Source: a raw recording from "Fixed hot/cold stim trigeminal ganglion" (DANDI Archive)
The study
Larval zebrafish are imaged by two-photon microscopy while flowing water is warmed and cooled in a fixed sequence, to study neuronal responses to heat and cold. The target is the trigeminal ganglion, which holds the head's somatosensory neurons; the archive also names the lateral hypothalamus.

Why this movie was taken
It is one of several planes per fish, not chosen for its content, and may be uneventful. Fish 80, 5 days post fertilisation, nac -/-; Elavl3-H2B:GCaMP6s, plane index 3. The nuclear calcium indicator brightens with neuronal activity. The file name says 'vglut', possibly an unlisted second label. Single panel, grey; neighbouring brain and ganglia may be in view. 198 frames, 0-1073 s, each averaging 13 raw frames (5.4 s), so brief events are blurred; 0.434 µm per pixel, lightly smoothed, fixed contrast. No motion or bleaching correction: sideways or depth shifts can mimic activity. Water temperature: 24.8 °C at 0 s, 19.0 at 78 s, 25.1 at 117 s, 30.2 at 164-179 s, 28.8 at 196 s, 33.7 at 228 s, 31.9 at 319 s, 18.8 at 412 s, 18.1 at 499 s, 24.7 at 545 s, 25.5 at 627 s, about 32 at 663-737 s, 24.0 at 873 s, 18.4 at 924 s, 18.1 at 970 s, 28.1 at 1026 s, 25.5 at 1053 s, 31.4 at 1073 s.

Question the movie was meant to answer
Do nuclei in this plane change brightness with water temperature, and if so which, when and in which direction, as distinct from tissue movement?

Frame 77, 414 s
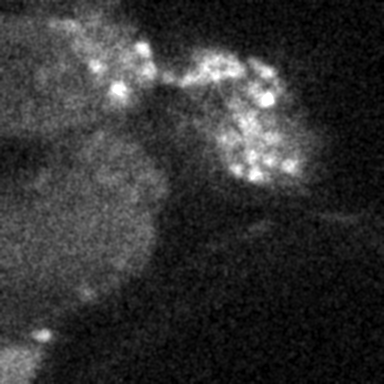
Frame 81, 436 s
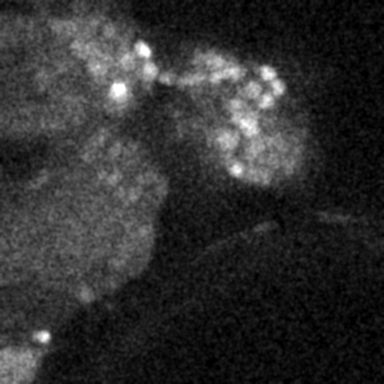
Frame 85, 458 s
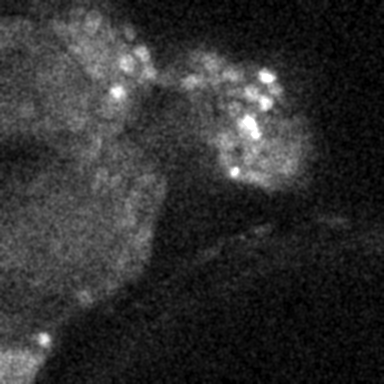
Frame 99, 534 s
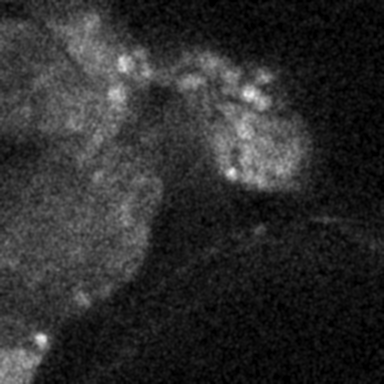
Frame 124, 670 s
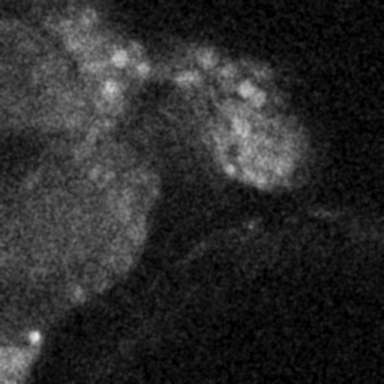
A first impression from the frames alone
One fixed neuron group fires together at unrelated temperatures. Seen: the same arrangement lights up near 414, 594, 844 and 1040 s, in steady cold, at constant 25 °C, in slow cooling and in renewed cooling. At 594 s the brain slice is reported unchanged until the next frame. Inference: temperature is not the common cause. Candidates are touch-sensitive neurons strained by a twitch, lateral-line afferents if this lobe is another ganglion, flow transients, or coupled spontaneous firing. Onset before detected movement leaves open that firing precedes the twitch.

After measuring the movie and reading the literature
One nerve cell group repeatedly flashes together
In two recordings of one young zebrafish, the same handful of sensory nerve cells beside the brain flashed together nine times at moments not set by water temperature; five of those flashes came with an unusual jolt of the tissue and four did not, so the fish's own twitches are a likely but unproven cause.

What could not be tested comes first: there is no tail record, cell label, depth reference or raw frame rate here, so cause and order are inferred. The direct test available, displacement of the brain, supports movement in 5 of 9 strong events and not in 4.

The lead's observation is real. In the rounded lobe near the eye, below a rim of cold-responsive cells, the same group lights at 414, 594, 844 and 1040 s. Maps correlate 0.75-0.88, and 7 of 7 measured nuclei rise in all four events. A template from 594 s alone recovers the other 3 of 3. Water was at 18.8-26.7 °C and never heating appreciably.

A second plane of the same fish shows the pattern in five more episodes, none at the first run's times although the temperature programme was the same. Neither temperature nor a fixed pump schedule therefore sets the strong events. Temperature still matters: 9 of 10 weak copies fall above 29.5 °C.

Focus alone is an unlikely cause. Frames best matched to the events by brain or rim texture show the group dark in 75 of 80 and 74 of 80 cases, and nearly all exceptions are other events. Yet 3 of 4 strong events leave an unusually large alignment residual, so some depth shift or warping accompanies them.

Processing could shape the result. Each frame averages 13 raw frames, so firing spread over 5 s would look simultaneous, and a twitch that returns to place would vanish. Fixed contrast may clip the brightest nuclei, which was not measured. Smoothing and resizing cannot make the same nuclei recur in two recordings.

Movement is the best candidate but not general. In the main movie 3 of 4 events have a top-decile step (p = 0.005). At 594 s the event frame is ordinary and the larger step follows, as the lead reported. In plane 1 only 2 of 5 do, and the other three are at chance. Eight of the 20 largest brain steps in the main movie lack the pattern. Other fish have co-active lobe areas, 10 of 26 with top-decile displacement, some on heating ramps.

I hold at about 50% that touch- or strain-sensitive head afferents are excited by the fish's own twitches. Shared drive preceding movement, lateral-line identity and heat-sensitive cells remain open. The nearest paper opened, PMC10423815, shows trigeminal responses to imposed touch in paralysed larvae; PMC5499942 names recording Rohon-Beard touch neurons during contraction as future work. What is left as new is one fixed group recurring without a programmed stimulus in one intact fish. Raw frames with tail video, and paralysis, would decide.

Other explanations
1. Shared external or spontaneous drive preceding movement (knock, bubble, irregular flow, or coupled firing that triggers the twitch): fits the 4 of 9 strong events without displacement and frame 110, where the larger step follows. A fixed pump programme is made unlikely by 0 of 5 coincident times. 20%.
2. Lateral-line or other afferents rather than trigeminal, driven by flow or body movement: lobe unlabelled. PMC10423815 reports trigeminal responses to head steps five-fold larger than anterior lateral line, a mild argument against. 15%.
3. Polymodal heat/touch neurons: 9 of 10 weak copies above 29.5 °C and ramp-locked events in other fish favour some heat drive; 4 of 4 strong main-movie events at 18.8-26.7 °C, without heating, speak against it as sole cause. 10%.
4. Depth shift: 3 of 4 large events have high unexplained residual (for it); matched-focus frames dark in 75 of 80 and 74 of 80, and 3 plane-1 events without displacement (against). No z-stack or second-channel reference exists, so not fully excluded. 5% for strong events, perhaps 25% for the weak copies.

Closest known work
Nearest opened: PMC10423815. Two-photon GCaMP6s in 4 dpf cranial ganglia; all recorded trigeminal neurons respond to imposed forehead touch steps, anterior lateral-line neurons more weakly. Same: ganglia, age, brief mechanical-type responses. Differs: paralysed fish, imposed stimulus, no fixed group across unprompted events in the passages read.
PMC5499942 (opened): silencing Rohon-Beard, DRG and trigeminal mechanosensory neurons alters swimming; recording Rohon-Beard cells during contraction is named a critical future experiment. Differs: no such recording.
PMC9522796 (opened): neonatal mouse trigeminal ganglion ex vivo, mostly unsynchronised spontaneous firing, some correlated neighbours. Differs: species, explant.
PMC4179717 and PMC6947483 (abstracts only): gating of sensory pathways during self-movement.
Left as new: the same trigeminal-region group recurring 9 times in one intact larva without a programmed stimulus, sometimes with tissue displacement.

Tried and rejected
First registration failed on a library argument, replaced in a check. Whole-frame registration of rec_16127483 failed on early drift; only frames 48-198 used. Whole-field blob count was dominated by rim cells and drift, replaced by lobe boxes. My earlier claim that movement accompanies the events generally: narrowed, since brain-only steps give 3 of 4 and 2 of 5. My earlier statement that the weak-copy set was partly chosen by eye was wrong: it is exactly the ten frames above r = 0.5 outside the strong events. Group wholly unrelated to temperature: not kept, because 9 of 10 weak copies are in hot water. Regular timing of weak copies was noticed by eye, not tested. Could not be run: raw-frame order, tail or pump record, paralysis, touch, z-stack.

